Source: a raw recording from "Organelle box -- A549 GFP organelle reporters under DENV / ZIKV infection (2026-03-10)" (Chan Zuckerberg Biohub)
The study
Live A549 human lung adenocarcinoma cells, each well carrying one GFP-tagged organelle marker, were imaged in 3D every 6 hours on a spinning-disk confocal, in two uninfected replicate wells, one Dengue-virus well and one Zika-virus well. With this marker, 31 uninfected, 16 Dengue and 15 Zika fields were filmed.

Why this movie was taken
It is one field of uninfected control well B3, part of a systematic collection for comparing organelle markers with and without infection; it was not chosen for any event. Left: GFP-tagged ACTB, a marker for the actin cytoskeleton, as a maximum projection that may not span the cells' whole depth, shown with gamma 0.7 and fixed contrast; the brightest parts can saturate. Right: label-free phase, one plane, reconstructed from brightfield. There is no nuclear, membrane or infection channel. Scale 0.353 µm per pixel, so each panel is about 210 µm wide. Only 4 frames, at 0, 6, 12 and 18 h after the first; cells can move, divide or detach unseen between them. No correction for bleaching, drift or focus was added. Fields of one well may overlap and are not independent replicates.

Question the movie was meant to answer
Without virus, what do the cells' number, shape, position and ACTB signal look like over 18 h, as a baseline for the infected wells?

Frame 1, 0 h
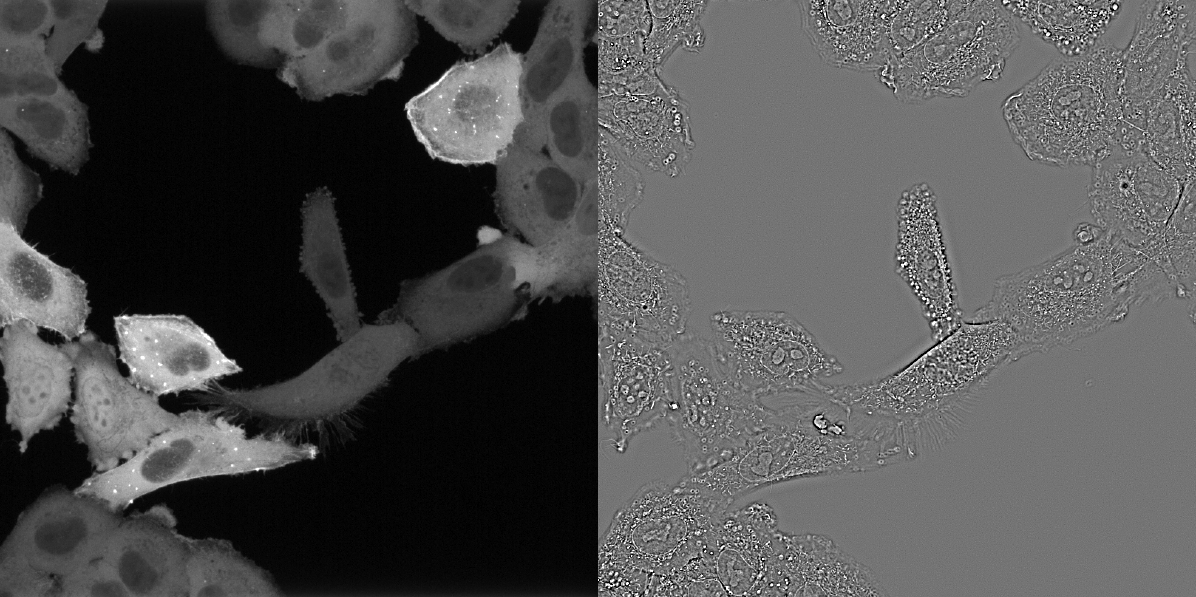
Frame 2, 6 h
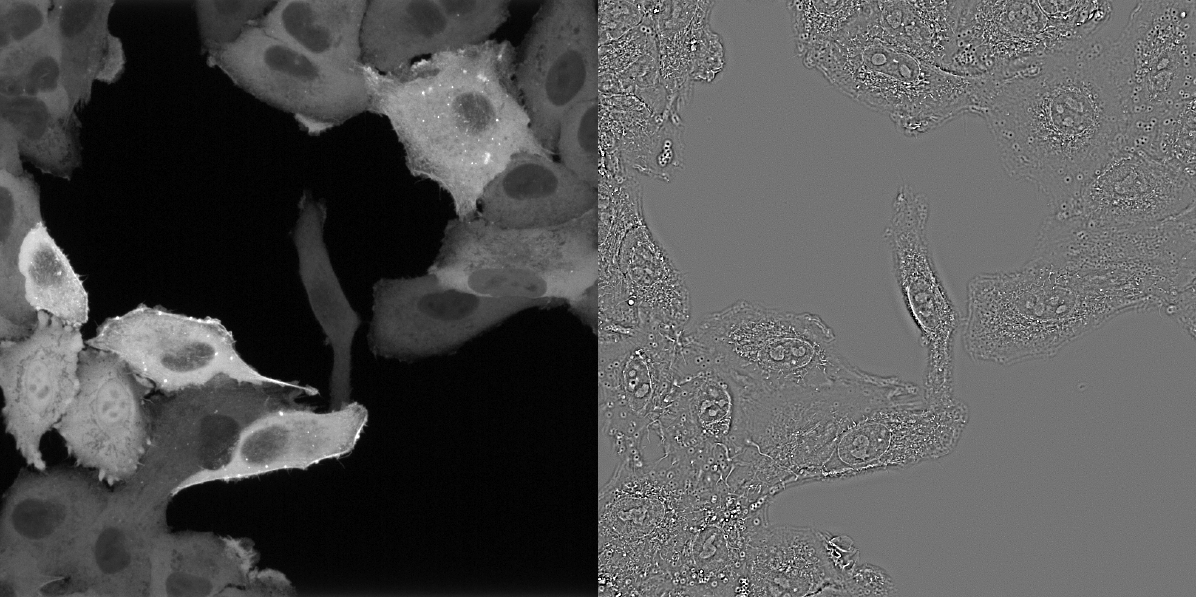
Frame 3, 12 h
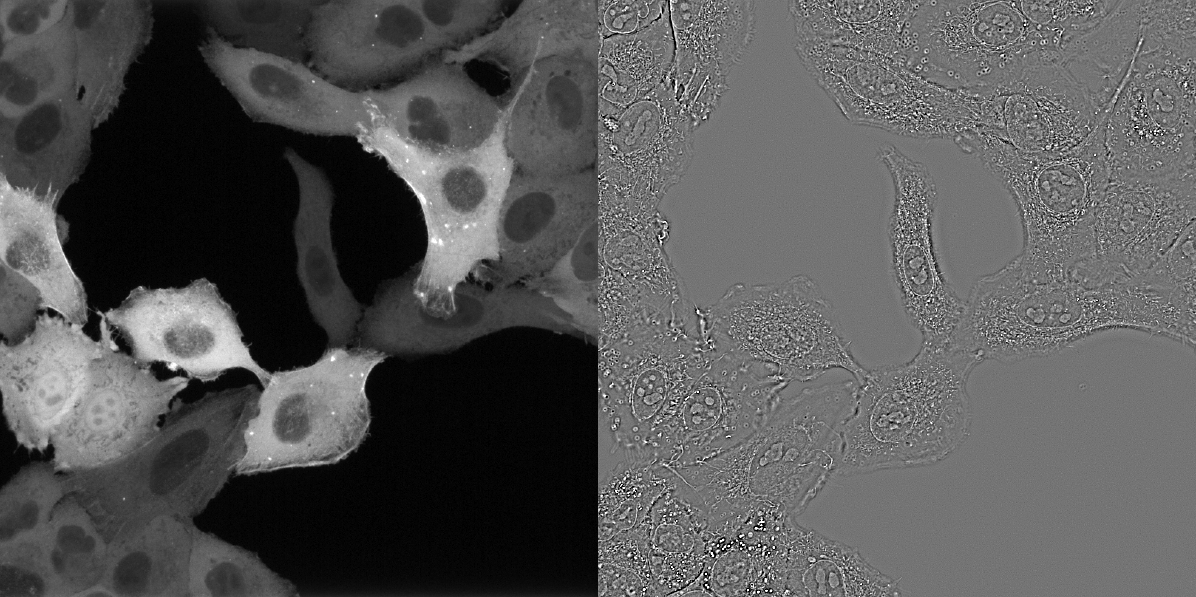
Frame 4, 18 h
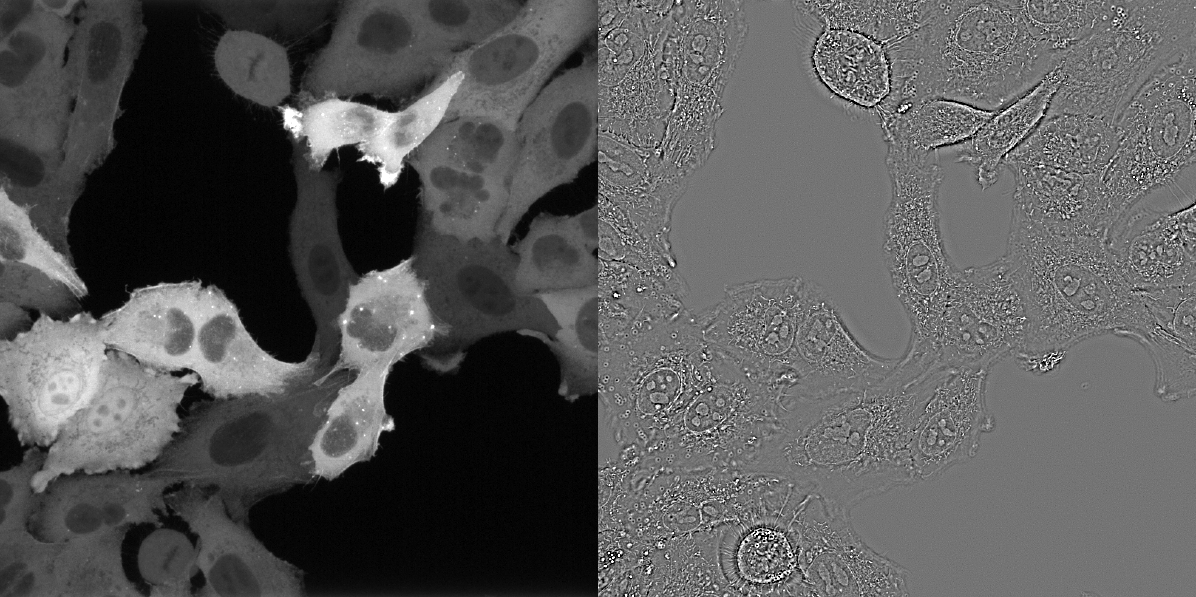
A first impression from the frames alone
A neighbouring pair keeps ACTB higher in the nucleus than in the cytoplasm for 18 h. Seen: these two nuclei stand out brighter than their cytoplasm with dark nucleolus-like bodies, most clearly at 12 and 18 h, while nearly all other nuclei are darker. Adjacency and persistence suggest a heritable state, but sisterhood was not observed. Inference: altered actin import or export, or a cleaved or truncated GFP product entering nuclei. Cell thickness alone does not readily make a nucleus brighter than its surroundings.

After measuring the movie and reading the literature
Two cells spread their actin label through nuclei
In one field of lung cancer cells with a glowing actin tag, two touching cells have nuclei about as bright as their surroundings in all four pictures over 18 hours, while most nuclei are about half as bright; leaked or broken tag is a likely but untested cause.

What cannot be decided here comes first. There are no single slices, no blot and no unbiased count of nuclei, so neither true nuclear enrichment nor its cause is tested.

Most cells in this uninfected field show tagged beta-actin about twice as bright in cytoplasm as in nucleus. Two touching cells at left do not. In 8 of 8 cell-frames their nuclei exceed the surrounding ring, and their dark bodies match nucleoli in phase. Ratios are 1.07-1.18 in the left cell and 1.16-1.34 in the right, against 0.40-0.49 in four well-outlined neighbour cell-frames. Across six movies, 299 automatic outlines had median 0.50 and maximum 0.90; the detector selects dark nuclei and includes some poor outlines, so it gives no frequency.

The excess itself is weak evidence. These are maximum projections of cells thickest in the middle. The profile has no step up at the nuclear edge, and in 5 of 8 cell-frames the brightest perinuclear sector exceeds the nucleus. One ordinary bright cell changed from 0.73 to 0.37 over 12 h, so projected ratios move with shape. Projection could thus produce the 10-30% excess; it less readily produces the loss of exclusion, which lasts four frames with nucleoli and nuclear rim in focus.

One cell in DENV_14 looks alike but is about equal, 0.91-1.05. I saw no clear case in the other four movies. The total is 3 cells in 6 movies, too few for any statement about infection.

I expected fewer actin spots and edges in the pair. At 0-6 h the pair has 0.3-1.9 puncta per 1000 px against 1.8-3.3 in bright neighbours, but at 12 h one neighbour also has none, and bright-pixel, dark-pixel and nucleolar contrast overlap. Loss of polymerised label is therefore not shown.

The explanation I prefer, at about 55% and by inference, is a reporter failure: mainly free or truncated GFP, which is published to spread equally between nucleoplasm and cytoplasm (PMC2843706), whereas adding GFP is reported to leave actin's uneven distribution unchanged (cited in PMC9437273). A nonpolymerising full-length fusion (20%) and altered actin transport (15%) remain open. The first reader named transport and truncated GFP together; the images cannot choose. Sisterhood or heritability was not observed.

The record reports nothing on this, and ten searches found no description of such cells. What remains is a small quality-control point: flag such cells when scoring nuclear actin. Single slices and a GFP/actin blot of sorted cells would decide.

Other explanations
1) Full-length GFP-ACTB that is poorly polymerised or not retained in cytoplasm: same appearance, not separable here; about 20%. 2) Changed actin import or export: fits raised nuclear signal, gives no reason for a ratio near 1; no transport measurement; about 15%. 3) Projection as the whole cause: cell thickness probably makes much of the 10-30% excess, and one ordinary cell's ratio moved from 0.73 to 0.37, but none of the outlined ordinary cells reached 1 and in-focus dark nucleoli and rim match phase; about 7%. 4) Passing state such as recent mitotic exit: unlikely, interphase nuclei in all 4 frames; about 3%. Saturation, gamma and bleaching do not explain it.

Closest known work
Nearest opened: PMC2843706 (passages): EGFP equal in nucleoplasm and cytoplasm; same near-1 ratio, but transfected COS-7 and no actin tag. PMC9437273 (passages): nuclear/cytoplasmic actin about 0.4 in fly salivary gland; cites that GFP does not alter actin's uneven distribution; no outlier cells. PMC4110419 (passages): NLS-EYFP-actin homogeneous in nucleoplasm of 95-99% of U2OS cells, still in cytoplasmic filaments; forced import. Openings only, not opened: PMC12860355 (importin-9), PMC7262588 (cAMP raises nuclear actin monomer), PMC13018090 (G-actin probes). What is left as new is only the presence of 3 such cells in this ACTB-GFP A549 collection; the mechanism is not shown.

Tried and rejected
First census run gave no output, probably a timeout; rerun with a lighter filter. High-pass skewness was dominated by cell edges and did not separate the pair. Puncta, bright-pixel, dark-pixel and nucleolus contrast overlap between classes, so my earlier 'few spots' argument is withdrawn as evidence of lost polymerisation. Two 18 h neighbour ellipses missed their nuclei. A dim elongated cell with indistinct nucleus at 0 h in the main movie looked near equal; thick, with labelled retraction fibres, not followed, not counted. Mitotic cells not counted. No unbiased frequency: phase nuclei were not segmented.

